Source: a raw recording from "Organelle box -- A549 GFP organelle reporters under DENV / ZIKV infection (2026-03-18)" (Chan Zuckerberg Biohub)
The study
Live A549 human lung adenocarcinoma cells, each well carrying one of six GFP-tagged organelle markers, are imaged in 3D every 6 hours on a spinning-disk confocal in two uninfected wells, one Dengue-virus well and one Zika-virus well. The collection allows organelles and cell shape to be compared between infected and uninfected cells.

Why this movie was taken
It is one field of an uninfected control well (A5); the marker was filmed in 16 control, 9 Dengue and 8 Zika fields. Left: GFP-tagged ATP1B3, a plasma membrane marker, as a maximum projection that may not span the cells' whole depth (gamma 0.7; brightest parts can saturate). Right: label-free phase, one plane, reconstructed from brightfield. Scale 0.353 µm per pixel. Only 4 frames, at 0, 6, 12 and 18 h after the first frame, so cells can move, divide or detach unseen between frames. Filming began a few hours after virus was added to the infected wells. No correction for bleaching, drift or focus was added. Fields of one well may overlap and are not independent replicates. The field was not chosen for any event and may be uneventful.

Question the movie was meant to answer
Without virus, what happens over 18 h to the number, shape and arrangement of the cells and to the level and distribution of the ATP1B3 signal, if anything, as a baseline for the infected wells?

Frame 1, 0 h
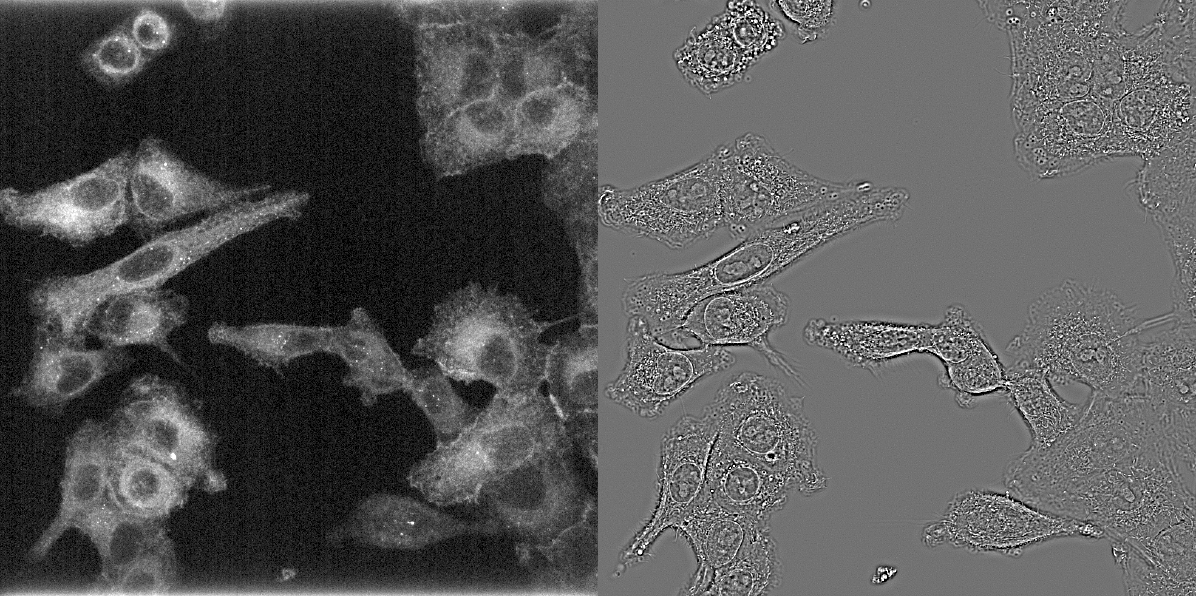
These A549 cells, from a human lung adenocarcinoma line, are attached but sub-confluent: nearly thirty cells form loose islands over about two-thirds of the field, with open substrate left for spreading, migration and division. GFP tags ATP1B3, the β3 subunit of the Na⁺/K⁺-ATPase. In other work, only assembled α:β complexes leave the ER for the Golgi and cell surface, unassembled subunits are held back, and surface pumps can be withdrawn by endocytosis (PMC8192048). At the surface the pump exports three Na⁺ for every two K⁺ imported.

ATP1B3 here fits that whole route rather than surface alone. It outlines cell margins, fine protrusions and some cell–cell contacts, but also fills the perinuclear cytoplasm, rims several nuclei and marks scattered puncta. The inner pool is probably ER and Golgi, the puncta probably endosomes or lysosomes, though the projection also overlays surface membrane on the cell interior. Nuclei stay darker, and levels differ between cells.

Shapes range from broad, flat cells with fringed edges to spindles with tapered tails, suggesting motility. One compact pair with bright perinuclear rings may be recent daughters or weakly spread cells; no clear mitotic figure is visible. The next 18 h test how growth, movement and pump distribution change without virus, the reference for Dengue and Zika wells.

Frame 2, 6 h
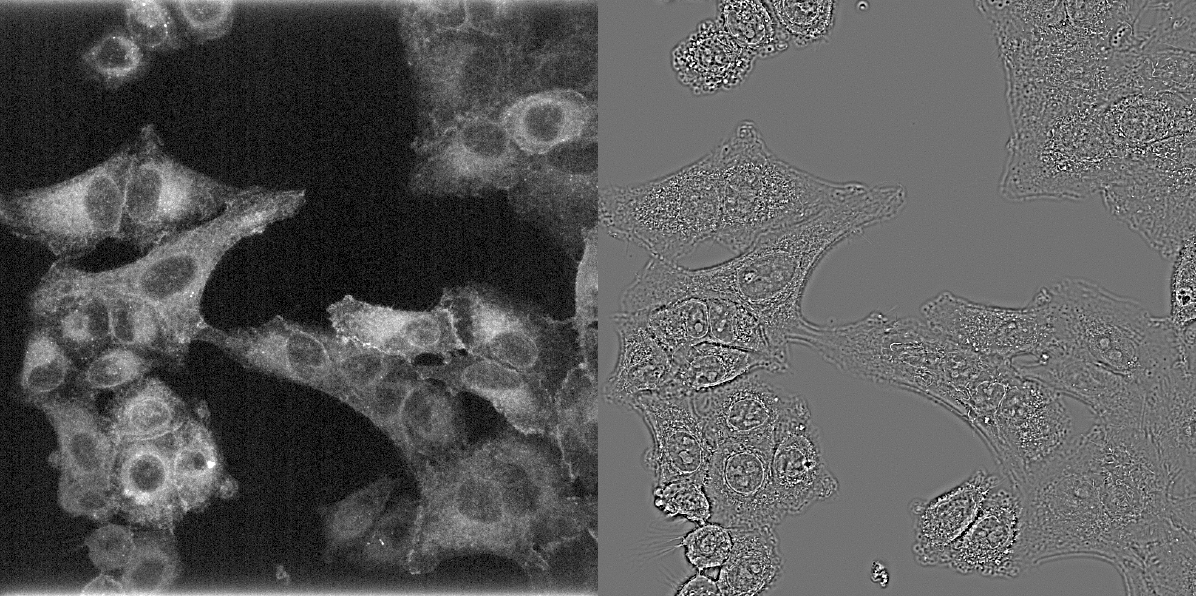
Cells are consolidating their islands by spreading, moving and probably dividing. The narrow chain of cells, in which four nuclei can be made out at both times, has broadened by about a third and merged further with the neighbouring island, so spreading alone can explain its growth. A thin process links its free end to the elongated cell opposite, so left and right groups are now joined. The smooth concave edges between anchored points suggest actomyosin tension along the shared margin.

The lone dim cell at 0 h is now a dim, tightly apposed pair, most simply its daughters, and one keeps bright puncta. Two cells below the elongated cell have been replaced by four smaller ones, consistent with two more divisions, though migration could contribute. In the lower-left island a rounded, refractile cell trails a fan of fine fibres and is joined by narrow necks to compact cells above and below. The fibres are probably retraction fibres. Such rounding and fibre formation accompany mitotic entry in other cells (PMC9106588), so these cells may be near division, but no chromosome plate is visible and simple retraction is possible.

ATP1B3 still marks surface and inner pools, with no clear overall rise or loss. Its brightest spots are punctate or juxtanuclear, in the lower-left island; one cell's ruffled contact edge comes next, where folded or overlapping membrane may add signal. The chain cells show fewer bright puncta and clearer nuclear rims, suggesting altered trafficking or simply different focus.

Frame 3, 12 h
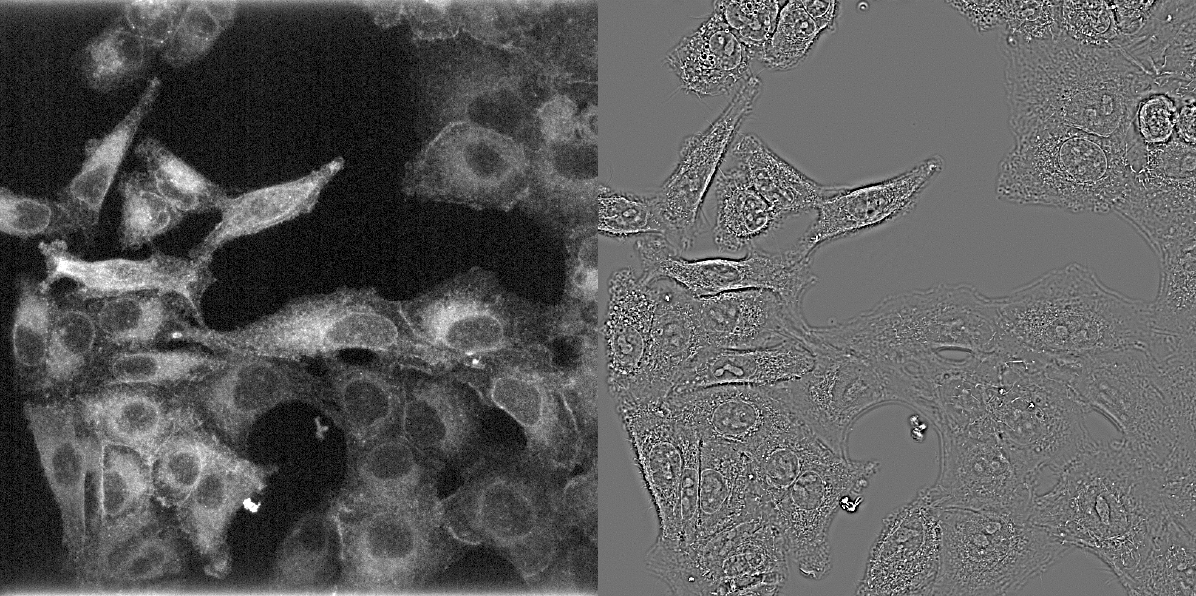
The cells keep multiplying and closing gaps, now with marked changes in shape. In the upper-left island, the two broad cells and the large elongated cell have given way to about six smaller ones, several of them narrow spindles. Divisions probably contributed, though neighbours could also have moved in from outside the field. Two spindles still joined by a thin process may be the elongated cell's daughters: together they cover roughly the area it covered at 6 h. A touching pair of rounded, refractile cells in the upper-right island could be finishing mitosis or newly divided.

Below, the compact lower-left cells have spread and joined the central sheet; a broad, dim cell now bridges them along a concave edge around the remaining open substrate.

ATP1B3 keeps its surface and perinuclear pools. It is brightest in one of those two joined spindles, even over the nucleus, probably because a thicker body and folded membrane stack up in the projection, though higher expression is possible. Narrowing alone does not explain it: the other narrow cells are, on average, about as bright as the cells they replaced. One lower-left contact is now sharply outlined, while the earlier ruffled bright edge has gone, so surface highlights are transient even without virus. The saturated clump at the lower-left margin is refractile in phase and probably debris, not pump at the surface.

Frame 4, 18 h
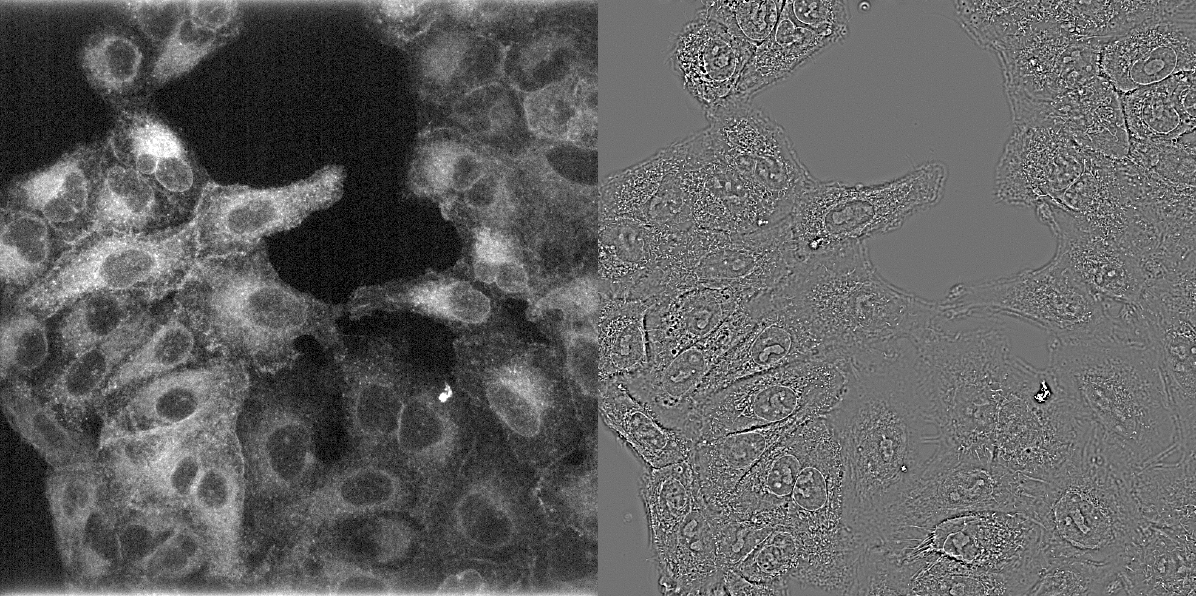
The cells are turning separate islands into a connected sheet over about 85% of the field, mainly by spreading. The upper-left spindles have flattened and closed the gaps between them, although one keeps a blunt protrusion over open substrate. The lower opening has mostly closed. The sheet is also being rearranged: left and right groups, already joined earlier, now meet along the upper margin by the thin tip of one narrow cell, with open substrate above it and a new gap just below. The rounded upper-right pair has probably become two flattened, touching cells at the edge of the field with similar ATP1B3, supporting completed division.

As the brightest spindle widens, its nucleus clears: signal over the nucleus falls by about a third, while signal summed over the cell does not fall. That favours flattening over loss of protein, but leaves higher expression at 12 h untested. New contacts carry granular, jagged ATP1B3 lines, probably interleaved membrane edges. Juxtanuclear pools remain strong, likely ER–Golgi; one especially bright cell has a small rimmed body beside its nucleus, possibly a micronucleus. In the lower-left island two nuclei stay pressed together, as at 12 h, without a clear cell border between them in phase, so this may be a binucleate cell or daughters not yet separated.

Over 18 h, this uninfected field gained cells and coverage without clear widespread death. ATP1B3 kept its surface and inner pools, so cell shape and cell-to-cell variation must be considered before attributing differences to virus.

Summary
ATP1B3 is the β3 subunit of the Na⁺/K⁺-ATPase. In other work, β subunits help the catalytic α subunit leave the ER for the surface (PMC8192048), where the pump maintains the Na⁺ and K⁺ gradients. Here it marks cell margins and contacts, and also perinuclear pools, nuclear rims and puncta, probably ER, Golgi and endosomes.

At 0 h, nearly thirty cells form loose islands. By 6 h they have spread, left and right groups are linked, and a lone dim cell has been replaced by a dim pair, probably its daughters. By 12 h several upper-left cells are narrow spindles, a rounded, refractile pair in the upper-right island suggests recent division, and concave edges under probable actomyosin tension border open substrate. By 18 h most spindles have flattened and the lower opening has largely closed, while the link along the upper margin has thinned to one narrow cell. Proliferation, migration and spreading probably all contribute, but six-hour gaps hide their individual shares.

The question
Largely answered for this field. Between 0 and 18 h, visible nuclei rise from about 28 to about 47, roughly 1.7-fold, and cells go from covering about 64% to 86% of the field; cells entering the field prevent a division rate. Shape changes reversibly, with spindles at 12 h and broader cells at 18 h, and no widespread death is evident. All four frames show ATP1B3 at the surface and inside, with strong cell-to-cell variation. Mean signal within cells stays within about 5%, and bright puncta keep a similar density across the field, although the chain cells lose some by 6 h. Neither net bleaching nor a field-wide change is apparent. Three other control fields, one from this well and two from another, also gain coverage, with mean ATP1B3 changing by about 10% or less. Absolute level, surface fraction and lineage remain unresolved, and this field alone cannot show any viral effect.

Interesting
1. The dim cell at 0 h is followed by a dim pair at 6 h with almost the same mean ATP1B3, below that of most neighbours. Expression level may pass through division, making bright and dim clones. Confidence is moderate for parentage, low for inheritance. Test by imaging every 10 minutes and correlating sister intensities with integrated 3D signal.

2. At 18 h, two cells with very bright juxtanuclear ATP1B3, one upper-left and one beside the central gap, lie against several or lobed nuclear profiles, and a lower-left pair of nuclei has stayed pressed together since 12 h. A control field from another well also has bright pools against paired nuclear profiles. These could be binucleate or micronucleated cells, some with enlarged Golgi or ER pools, or simply overlapping neighbours. Confidence is low. Test with DNA, lamin and Golgi markers in 3D, plus lineage tracking.

3. At 18 h, faint phase texture covers a central strip where ATP1B3 is only slightly above open substrate, about a third of the signal in a neighbouring lamella. Thin lamellae or low expressers may fill it, or their membrane may lie outside the projected depth; the gap just under the narrow cell, by contrast, looks truly open. Confidence is moderate that cells cover the strip, low on cause. Test with a membrane dye, full-depth stacks and surface ATP1B3 staining.

